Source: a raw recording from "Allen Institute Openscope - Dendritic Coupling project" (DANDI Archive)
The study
Awake head-fixed mice, free to run on a wheel, watch Gabor-patch sequences or natural movies they were habituated to, whose patterns are violated in later sessions. A dual-beam two-photon mesoscope images two depths of visual cortex at once, to study coupling between apical dendrites and cell bodies.

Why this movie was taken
It samples a session with violations. Male mouse 635489 (Cux2-CreERT2;Camk2a-tTA;Ai93, 161 days) expresses GCaMP6f in layer 2/3 pyramidal neurons (brighter when calcium rises); lateromedial visual area. Left: nominal 50 µm, aimed at apical dendrites, may include upper somata. Right: nominal 186 µm, aimed at cell bodies. A bright cell can ghost at the same spot in the other panel. 'Fixed' Gabor sequences run throughout (four 0.3 s images, 0.3 s blank, every 1.5 s); surprise sequences at 7.9-10.6, 25.9-28.6 and 42.4-46.6 s. Mean running speed is 0 throughout. Clip 0-50.17 s, 160 frames, each averaging 3 raw frames (9.5 Hz; about 0.3 s), so faster changes are blurred. Motion-corrected and denoised by the authors; contrast fixed but separate per panel, gamma 0.7. Scale not recorded; picture may be rotated or mirrored.

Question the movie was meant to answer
Does activity in the dendritic and somatic planes, and its coupling, depend on whether visual input matches the expected pattern?

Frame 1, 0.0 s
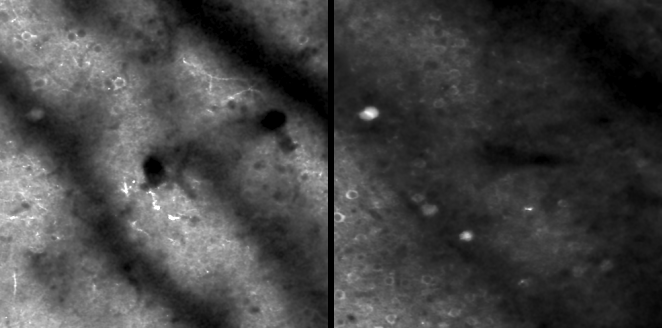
Layer 2/3 pyramidal neurons of the lateromedial visual area send apical dendrites toward the brain surface, where the tufts receive much of the long-range feedback. Feedforward and local input falls largely on dendrites nearer the soma. Spikes and strong dendritic depolarization let calcium in, and GCaMP6f reports it by brightening within a fraction of a second and dimming more slowly. The experiment asks whether a broken visual sequence changes activity in either compartment, or the coupling between them. The expected sequence is playing now, with the mouse still.

At this moment most of the population looks quiet. Deep somata are dim rings, because the sensor is largely excluded from their nuclei, in a weakly glowing neuropil of fine processes. Three somata look filled across the nucleus: the brightest, or upper one, a second bright one lower down, and a dimmer middle one close to it. They may be firing, but a filled nucleus can also mean sensor overload in an unhealthy cell, and only changes over time will tell. In the shallow plane, several thin dendrite segments stand out, through calcium or high expression, beside a few ring-shaped upper somata. The pale body matching the brightest deep cell's position is probably its ghost. Blood vessels absorb light and contain no sensor, so they form the dark bands and round holes.

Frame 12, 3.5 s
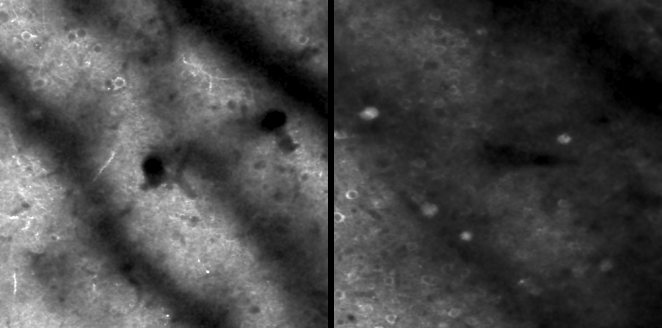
Under the expected sequence, neurons are active sparsely and at different times. In the shallow plane, the bright dendrite segments beside the central vessel fade together and are nearly back to baseline by about 1.9 s. Such shared decay suggests calcium being cleared from several branches of one tuft, perhaps after a back-propagating spike burst or a dendritic spike, although the branches cannot be traced to one cell. A small bright process in the deep plane fades over the same period and could be a deeper part of that neuron.

One deep soma flares by 1.9 s and is nearly dim again by 2.8 s, a normal transient. Another brightens by 3.5 s, as a long, straight shallow dendrite lights up; nothing shows that they are connected. The two filled somata dim too, so some of their signal was calcium, but the brighter one stays high, leaving overload possible. Its pale shallow counterpart fades with it, supporting the ghost reading.

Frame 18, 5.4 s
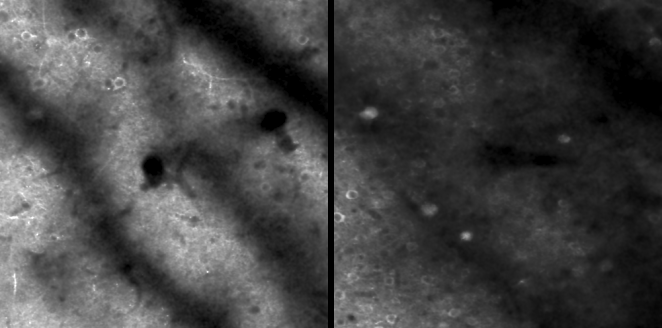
A short burst of activity recruits a scattered set of neurons at both depths, while many neighbours stay quiet. At 4.1 s a superficial neuron near a vessel fires strongly: its soma and two thick processes go from invisible to saturating within one frame, stay bright to 4.7 s, and have largely faded by 5.4 s. That suggests a spike burst with calcium entering soma and proximal dendrites almost together, but the frame rate cannot show which led. Two ring-shaped upper somata also flare, one peaking at 4.4 s and the other near 4.7 s, so this plane clearly mixes somatic with dendritic signals.

Several deep somata light up at 4.1-4.4 s and are mostly dim by 5.0 s. None sits opposite the large superficial cell, so they are unlikely to be its ghosts. The neuropil brightens with them, by about 4% at both depths, peaking at 4.4 s and back to baseline by 5.0-5.4 s. Neuropil sums many thin axons and dendrites, so this weak rise suggests a brief common drive to the network, from shared visual input or internal state. The expected sequence is still playing, so it does not require surprise. The straight dendrite dims by 3.8 s, before this burst.

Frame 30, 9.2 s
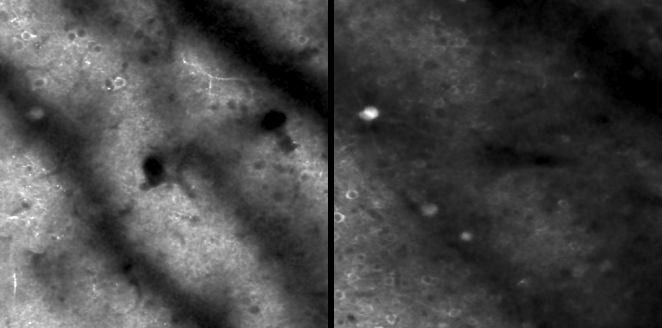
The brightest deep neuron fires a strong burst just before the first surprise sequence, so surprise cannot have triggered it. Its soma had settled to a moderate level, then saturates by 7.3 s as thin dendrites appear around it and a nearby oblique process lights up, perhaps one of its branches. The dendrites have largely faded by 7.9 s, while the soma is still bright at 9.2 s. Thin processes, with more membrane per volume, usually clear calcium faster. The nucleus, where calcium and sensor signals are typically slow, may prolong the somatic glow. This cell is therefore still excitable, although its filled nucleus and slow recovery leave sensor overload possible. Its pale shallow counterpart rises and falls with it, further supporting a ghost. A separate small point in the shallow plane, well away from the ghost, also lights with the burst from 6.9 s and fades over the next 2 s. It could be this cell's apical dendrite crossing the plane, but one coincidence cannot show that.

In the first 1.3 s of the surprise sequence, no widespread response appears at either depth. One small deep soma brightens modestly around 8.8-9.2 s, while another active at 5.4 s has dimmed, consistent with the sparse activity seen before.

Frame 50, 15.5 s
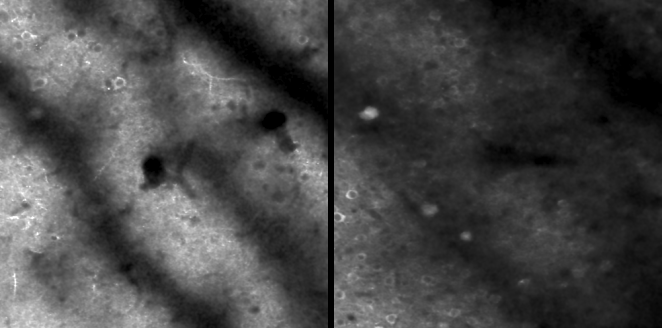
The brightest deep neuron fires again late in the surprise sequence, then recovers as the expected one resumes. By 10.1 s its soma is saturating, with thin dendrites and the nearby oblique process lit, as in the burst before surprise. This repeat makes it more likely that the oblique process is its branch. The small shallow point that lit with the first burst lights again from 10.1 s, which makes it a better candidate for this cell's apical dendrite. The dendrites have faded by 11.4 s, while the soma stays saturated, then declines over about 4 s to a moderate level. Slow nuclear clearance or further spikes could explain that lag. The full-looking nucleus still permits overload, but the cell remains excitable and can recover. Its shallow ghost follows.

The lower filled soma rises modestly at the same time, peaking at 10.4 s and back by about 11.4 s, and neuropil at both depths brightens weakly at 10.7 s. Some common drive is therefore likely, but a similar burst and a similar neuropil rise occurred before any surprise, so neither can be attributed to it. Elsewhere, activity stays sparse: after the expected sequence resumes, one deep soma flares at 12.3 s and another at 13.3 s, each dim by the next view. By 15.5 s a straight shallow dendrite beside a vessel lights up, with no deep partner evident.

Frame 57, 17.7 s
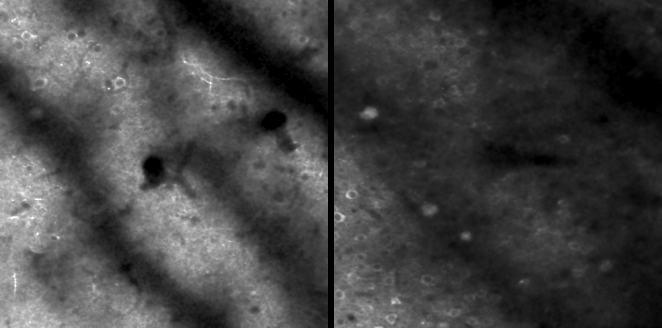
Deep neurons fire one after another rather than together, each with a brief calcium transient, as the expected sequence continues. One soma brightens by 15.8 s and is fading by 16.4 s. A second, far across the field, flares at 16.1 s and is nearly dim by 17.0 s. A third is bright at 17.0 s and faint by 17.7 s, when a fourth, small soma lights up. Such scattered timing fits cells tuned to different images or firing spontaneously, and one pass cannot separate these. The brightest deep neuron shows no new burst and keeps declining.

In the shallow plane, the straight dendrite beside the vessel fades within about 0.3 to 0.6 s, as expected for fast calcium clearance from a thin process. Two other short segments light later and separately: one across that vessel by 17.0 s, and one on the far branched dendrite by 17.4 s, still bright at 17.7 s. They may be local dendritic events or parts of cells firing out of view. None of these dendrites can be traced to a deep soma, so these events do not show coupling.

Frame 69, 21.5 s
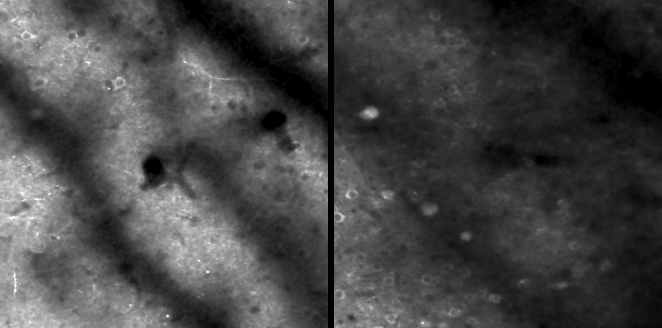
The brightest deep neuron fires a third time, now well away from any surprise: the expected sequence has been running for about 9 s. Its soma settles to a low plateau by about 18.9 s, rises sharply by 19.6 s, stays high at 20.2 s, then declines. The nearby oblique process lights again at 19.6 s and is gone by 20.2 s, strengthening the case that it is this cell's branch. The small shallow point lights as well, for the third burst out of three, peaking near 19.9 s and fading by about 20.8 s. That makes it probable that this neuron's calcium signal reaches its apical dendrite. The soma recovers faster than before and few surrounding dendrites show, so this was probably a smaller burst. Repeated bursting in both contexts points to spontaneous or expected-stimulus drive.

Other deep cells remain sparse and staggered: one soma flares around 18.9 s, and by 21.5 s a few scattered somata brighten. In the shallow plane, the branched dendrite across the vessel dims, while isolated bright points appear from 20.8 s. Those may be spines or dendrites crossing the plane, but they are too small to assign to a cell.

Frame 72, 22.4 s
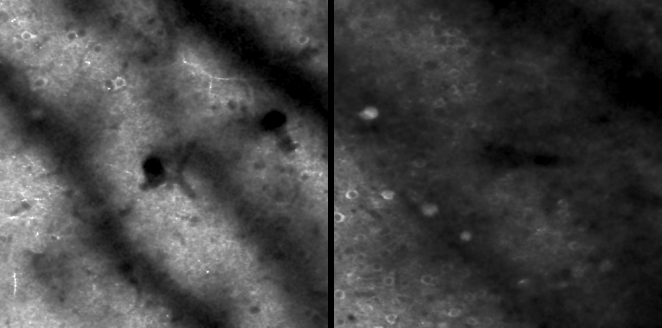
Under the expected sequence most of the deep cells active at 21.5 s shut off, but single neurons keep firing in turn. One ring-shaped deep soma near a vessel, bright at 21.1-21.5 s, dims at 21.8 s and then flares again, more strongly, at 22.1 s, fading by 22.7 s. Two transients about 1 s apart fit two short spike bursts with most of the calcium pumped out between them. Another deep soma peaks at 21.8 s and is back to baseline by 22.4 s, while an elongated bright cell or process farther along fades more gradually. The brightest deep neuron dims only slightly, still consistent with slow nuclear clearance.

In the shallow plane, a short dendrite segment beside the central vessel brightens at 21.8 s, persists at 22.1 s and has largely faded by 22.4 s. A longer beaded dendrite across the vessel follows nearly the same course, from 21.5 to 22.4 s, so the two could be stretches of one arbor or two cells sharing input. Neither matches the double firing of the ring-shaped soma, and no deep partner is evident. Some isolated points fade, but one stays bright, so it may hold lasting calcium or simply contain more sensor.

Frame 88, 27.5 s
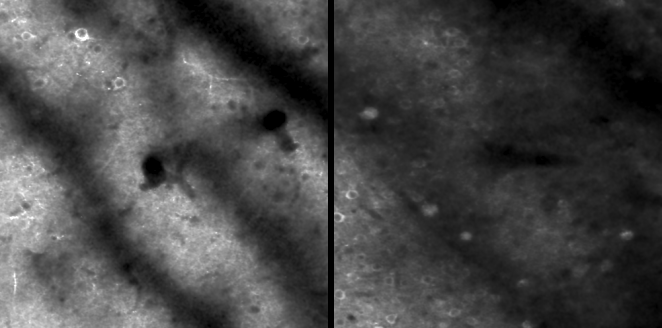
A neuron in the upper layer fires twice around the second surprise sequence, and its second burst is the best surprise candidate so far. Its soma is dim at 25.2 s, faintly raised at 25.6 s, clearly raised at 25.9 s and peaks at 26.5 s with a short process lit. It falls by about a third by 27.1 s, then brightens again at 27.5 s. The first rise starts at or just before sequence onset. In earlier recordings with this design, only the fourth image, 0.9 s into the sequence, was replaced (PMC10192216). If that holds here, the first burst preceded any unexpected image, while the second began about 0.6 s after one. Spontaneous bursting could look the same. Its dark nucleus argues for a healthy cell.

Before surprise, deep cells keep taking turns: one soma flares at 23.3 s, another builds to a peak at 24.9 s and fades by 26.5 s, and a third is bright at 24.3-24.9 s. By 27.5 s one more deep soma is lit, but no population-wide response follows surprise. The brightest deep neuron keeps dimming, so this surprise has not yet recruited it. In the shallow plane, branches at one edge light at 24.9-25.2 s, and a few fine points line up from 24.9 s, before the upper soma flares; none can be assigned to it.

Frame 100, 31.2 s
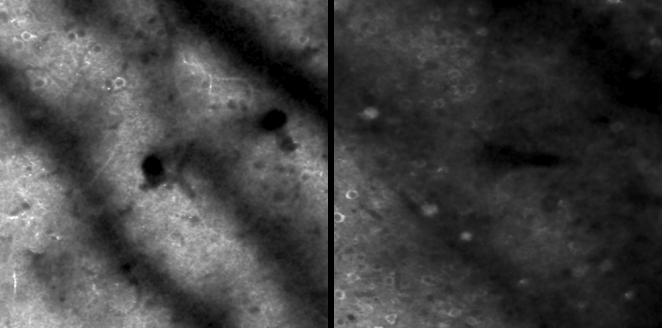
Small groups of deep neurons now fire together, in the clearest co-activation so far, but it straddles the end of the surprise. At 27.8-28.1 s, still within the surprise, several scattered somata flare and the neuropil brightens weakly at both depths; most of these cells are dim by 28.7 s. A larger set builds up cell by cell from 28.4-29.0 s, peaks at 29.3-29.7 s, after the expected sequence resumes, then fades by 30.6 s. One neuron fires in both groups, more brightly the second time, while the filled soma beside it stays steady. The groups could reflect surprise, the return of the expected images, or shared internal state; similar co-activation with a neuropil rise occurred at 4.1-4.4 s without surprise.

The upper-layer candidate holds its second rise until 27.8 s, is halfway down at 28.1 s and near baseline by 28.7 s. Each of its bursts lasted about a second, so surprise did not keep it firing throughout.

In the shallow plane, several short segments and a curved branch flare at 28.7-29.0 s, and a straight dendrite beside the vessel brightens by 29.3 s, peaks at 30.3 s and is faint by 31.2 s. The straight one outlasts most of the deep flares, but without a traceable soma this overlap does not show coupling.

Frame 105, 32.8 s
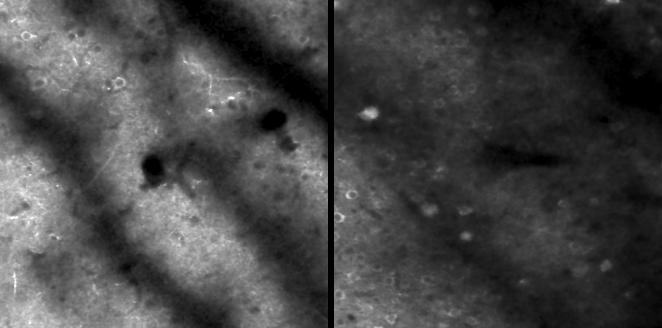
Dendrites in the shallow plane flare abruptly about 4 s after the surprise ended, with the expected sequence running. After a quiet second, a row of bright points and short segments appears by 32.5 s beside the branched dendrite across the vessel, and is still bright at 32.8 s. Their shared onset and alignment suggest one dendrite, or several branches of one tuft, weaving through the plane, probably driven by a back-propagating burst or a dendritic spike. A separate short process farther away lights at the same time, so more than one cell may be involved.

Deep somata stay sparse: one flares only at 31.9 s, another is brightest at 32.5 s, and a third brightens at 32.8 s. The brightest deep neuron also starts its fourth rise at 32.8 s, again outside surprise, which further supports spontaneous or expected-stimulus drive. The shallow points do not lie opposite any of these somata, so they are unlikely to be ghosts, but near-coincidence alone does not show coupling.

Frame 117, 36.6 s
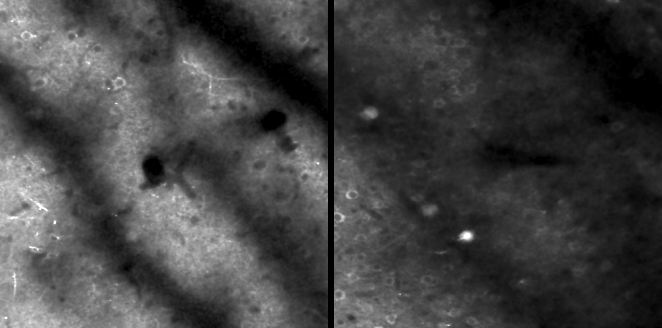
The lower filled deep neuron and a patch of shallow dendrites light up in the same frame, about 8 s after the surprise ended. This is a different cell from the one that burst before. Its soma, moderate through 36.0 s, nearly doubles at 36.3 s and saturates by 36.6 s as a fine process nearby brightens, suggesting a strong spike burst. Over the same step, several branching shallow segments flare together, probably one tuft or a few neighbouring ones. They lie well to one side of that soma, so ghosting is unlikely. A slanting apical dendrite could link them, but one shared onset also allows common input to several cells.

The earlier shallow row is gone by 33.4 s, as expected for fast clearance from thin dendrites. The upper filled soma peaks at 33.1 s and is back down by about 34.1 s, so that rise was brief. Another deep soma peaks at 33.4 s and is dim by 34.1 s. One next to the lower filled soma peaks at 32.5, 34.1 and 35.7 s. Its spacing of about 1.6 s is close to the 1.5 s sequence, so it may respond to one of the images, although three peaks cannot prove phase-locking.

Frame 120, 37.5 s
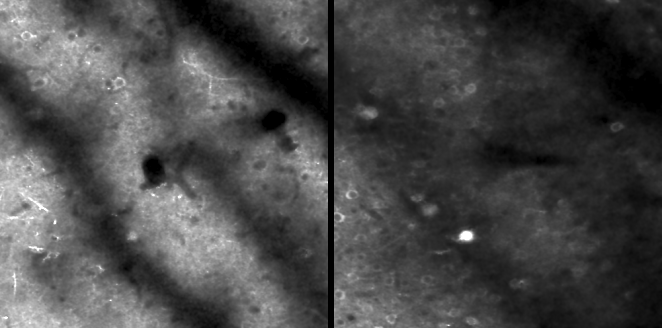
Several deep neurons begin to fire together about 9 s after the surprise ended. At 36.9 s most are still dim; by 37.5 s scattered ring-shaped somata brighten, among them one far across the field and one beside each of the other two filled somata. The neuropil starts to brighten with them at both depths. Shared visual input or a brief change in internal state could explain this, and its occurrence so long into the expected sequence again shows that co-activation does not require surprise. Their dark nuclei suggest healthy cells.

The lower filled neuron, which produced the flare at 36.6 s, fires again at 37.2 s: its soma steps up beyond the display limit, its nearby process brightens, and a ghost strengthens opposite it. The shallow dendrites that flared with it at 36.3 s step up in the same frame, and a short curved segment joins them. Matching both steps of the soma's rise makes a link between this cell and these branches more likely than one coincidence did. Back-propagating spikes or a dendritic spike could fill them, and the frame rate cannot show which came first. Points that line up below a vessel may belong to another dendrite.

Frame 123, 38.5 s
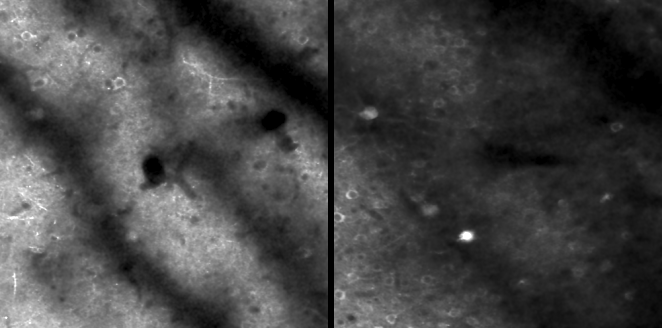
The deep group that began firing at 37.5 s peaks and breaks up within about a second, with its members recovering separately. One ring-shaped soma is already dim by 37.9 s, just as others peak, including the far cell and the one touching the upper filled soma. The latter vanishes by 38.2 s, while the one beside the middle filled soma lasts until then. A small elongated cell or process brightens at 38.2-38.5 s as these fade. The neuropil peaks at 37.9 s at both depths, about 4-5% above baseline and stronger than in the earlier episodes, and is back by 38.5 s. Loosely timed firing over a brief, shared rise fits a common drive to the network better than one synchronous volley.

The lower filled neuron stays saturated, but its nearby process and its ghost fade, so its calcium is probably falling. The upper filled soma changes little, while its own faint ghost edges up.

In the shallow plane, the dendrites that had followed the lower filled soma have mostly cleared by 38.2 s, faster than the soma, as expected for thin processes. One upper soma flares at 37.9-38.2 s with the deep group, so the shared drive reaches neurons at both depths.

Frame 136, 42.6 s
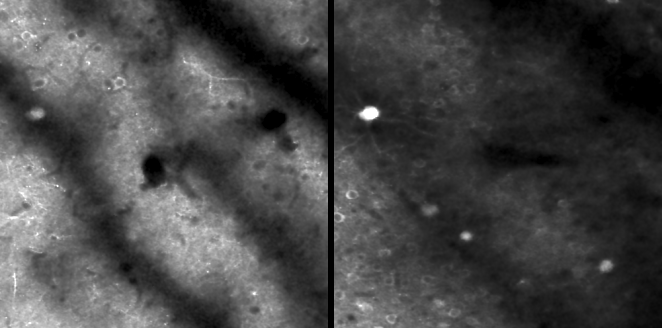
All three filled deep neurons have now burst within about 4 s, before the third surprise begins at 42.4 s. The middle one, steady until now, fires at 38.8-39.1 s: its soma more than doubles, with dendrites lit around it and a long straight oblique process pointing at it, and it is nearly back by 40.1 s. In the shallow plane a short dendrite segment flares in the same two frames, with nothing matching at that spot in the deep plane, so it could be this cell's apical branch, on one coincidence.

The upper neuron follows with its most complete burst so far. It rises by 39.1 s, then by 39.8 s saturates as dendrites light up on several sides, showing calcium in both soma and branches. The dendrites dim by 40.4 s, brighten again at 41.0-41.3 s, then fade, so a second burst is likely; the soma stays saturated, probably through slow nuclear clearance. Its ghost peaks at 41.3 s, revealing that later rise despite saturation. The small shallow point that lit with its earlier bursts lights again, so its apical dendrite probably shares the signal. The oblique process beneath this soma brightens with it as before, and so is probably its own. The lower neuron keeps dimming throughout.

At 42.6 s a ring-shaped deep soma is bright, but it was faintly rising from 40.4 s, so surprise cannot have started its activity.

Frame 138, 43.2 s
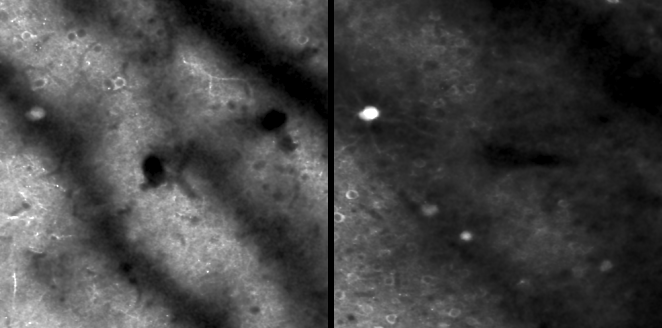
Activity runs down during the first 0.8 s of the third surprise, with no clear new response at either depth. The deep soma that was already rising before the surprise dims at 42.9 s and is faint by 43.2 s, the fast decay expected of GCaMP6f once spiking stops. Surprise therefore did not start its activity or keep it going.

The upper filled soma still saturates the display, but the fine dendrites around it keep fading and its shallow ghost weakens slightly. Its calcium is probably falling, with no sign of a further burst.

In the shallow plane, a small bright spot loses most of its signal by 42.9 s. It does not lie opposite the fading deep soma, so it is not that cell's ghost. The same spot brightened with that soma near 1.9 and 24.5 s, so it is probably one of its dendrites crossing the plane, dimming with its soma. It stayed dark when the soma fired at 29.0 s and rose only weakly at 33.4 s, so weaker somatic events may not always reach it. A late surprise response remains possible: in earlier recordings with this design only the fourth image, 0.9 s in, was replaced (PMC10192216).

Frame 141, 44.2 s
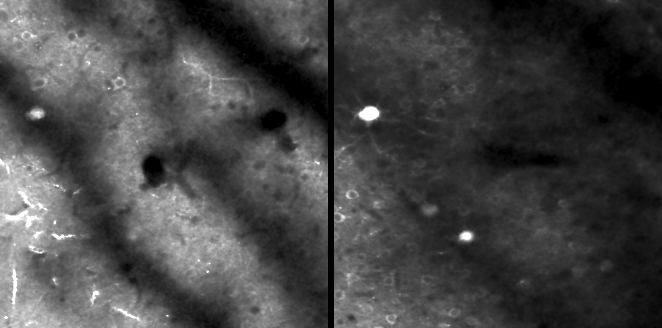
A widespread dendritic calcium event sweeps the shallow plane 1.1-1.5 s into the third surprise, as two filled deep neurons fire. At 43.5 s both compartments are still quiet; by 43.9 s many branching segments on one side of the vessel light together, and most brighten further by 44.2 s. Several glowed faintly beforehand, so these are sensor-bearing dendrites loading with calcium, probably the tufts of more than one neuron.

In the deep plane, the upper filled neuron's surrounding dendrites relight at 43.9 s and its ghost strengthens, revealing a new burst despite the saturated soma; its small shallow point relights too. The lower filled soma also begins to brighten then, and does so strongly at 44.2 s. The shallow branches that flared with the lower cell at 36.3-37.2 s light again, about two thirds of them, and rise mainly at 44.2 s, in step with that soma. That second pairing makes them probably its tuft. The remaining branches, dark at 36.6 s, lead by one frame and may belong to another cell.

This is the strongest surprise-period coincidence so far. If only the fourth image differs, as in earlier recordings (PMC10192216), it follows the first unexpected image by about 0.6 s. However, the lower cell and its branches fired together at 36.3 s without surprise, and most ring-shaped somata stay quiet, so a surprise effect is not established.

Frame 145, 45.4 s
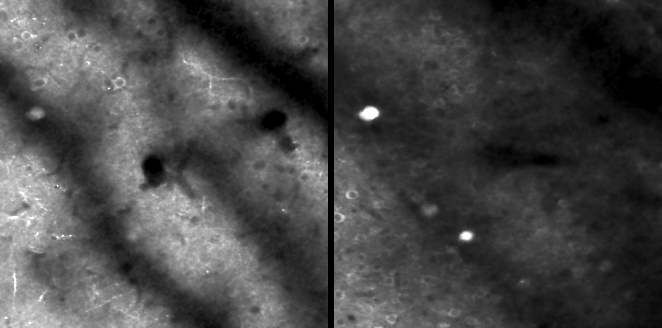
The dendritic event proves brief: the shallow branches dim together after 44.2 s, many are much weaker by 44.8 s, and only a few glow at 45.4 s. This shared decline fits synchronized calcium loading being cleared from thin processes. The surprise is still running, so it did not sustain the activity. The straight branch and a short beaded one last longest, perhaps from larger calcium loads or more sensor. A few fine oblique processes become visible by 44.8 s, and may belong to another dendrite.

In the deep plane, the upper filled neuron's dendrites vanish by about 44.8 s and its ghost weakens steadily, so its calcium is falling although the soma still saturates. The lower filled soma peaks at 44.5 s, and the faint ghost opposite it is clearest then too, one frame after the dendrites peaked at 44.2 s. Slow nuclear filling could explain that later peak, so it does not show that dendrites fired first. Most ring-shaped somata stay quiet. At 45.4 s a process beside the lower soma brightens again and the neuropil rises weakly at both depths, but the tuft does not relight, so the large event is not repeated.

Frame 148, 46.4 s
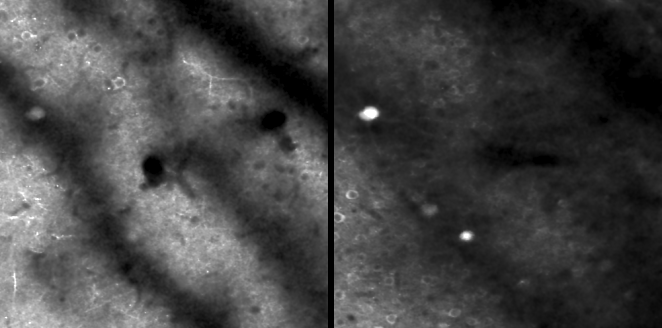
Both compartments keep recovering as the third surprise nears its end at 46.6 s, and neither shows a second wave. The surprise images are therefore still on screen without visibly driving new activity. In the deep plane, the upper filled neuron's ghost weakens further and the lower filled soma's saturated core shrinks gradually. No dendrites relight around either, so calcium is probably still being cleared slowly from somata and nuclei. A faint, fine process near the lower filled soma at 45.4 s is almost gone by 46.1 s, the faster recovery typical of thin neurites.

In the shallow plane, the last short segments and several isolated points fade, mostly by 45.8-46.1 s. The straight branch and the short beaded one are weaker but still visible, and the branched dendrite across the vessel stays steady, so some of this remaining glow is probably baseline sensor. Ring-shaped somata at both depths barely change. Slow somatic decay now outlasts the dendritic event, but that reflects clearance and sensor kinetics as readily as any difference in firing.

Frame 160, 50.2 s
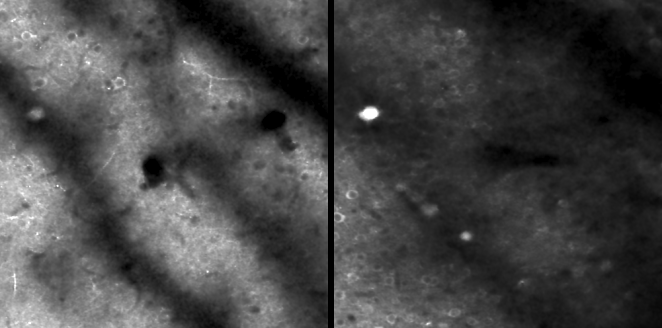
The upper filled deep neuron fires another strong burst about 3 s after the expected sequence resumes, so surprise is not needed to drive it. Its soma first recovers almost below the display limit by 48.6 s. At 49.2 s it saturates again, with fine dendrites lit around it and a stronger shallow ghost. The dendrites fade by 50.2 s while the soma stays saturated, repeating its fast-neurite, slow-soma recovery. The lower filled neuron keeps dimming throughout, so the two need not fire together.

The small shallow point that has followed this cell lights again at 49.2 s, so its apical dendrite probably fills with each burst. The shallow tuft that flared at 43.9 s does not relight, nor did it in this cell's bursts at 39.8 and 41.3 s. That fits a tuft belonging to other neurons, part of it probably to the lower filled cell, which is silent now. The thin, straight shallow dendrite beside a vessel, active several times before, is visible again from 49.8 s, with no traceable soma.

Elsewhere, deep somata again take turns: one flares at 47.0 s, two far across the field at 48.3 s, and others at 49.5 s. Overall, this clip shows similar activity in both contexts, and one pass cannot establish a surprise effect. Soma and shallow dendrite do rise together in a few cells, under both kinds of sequence.

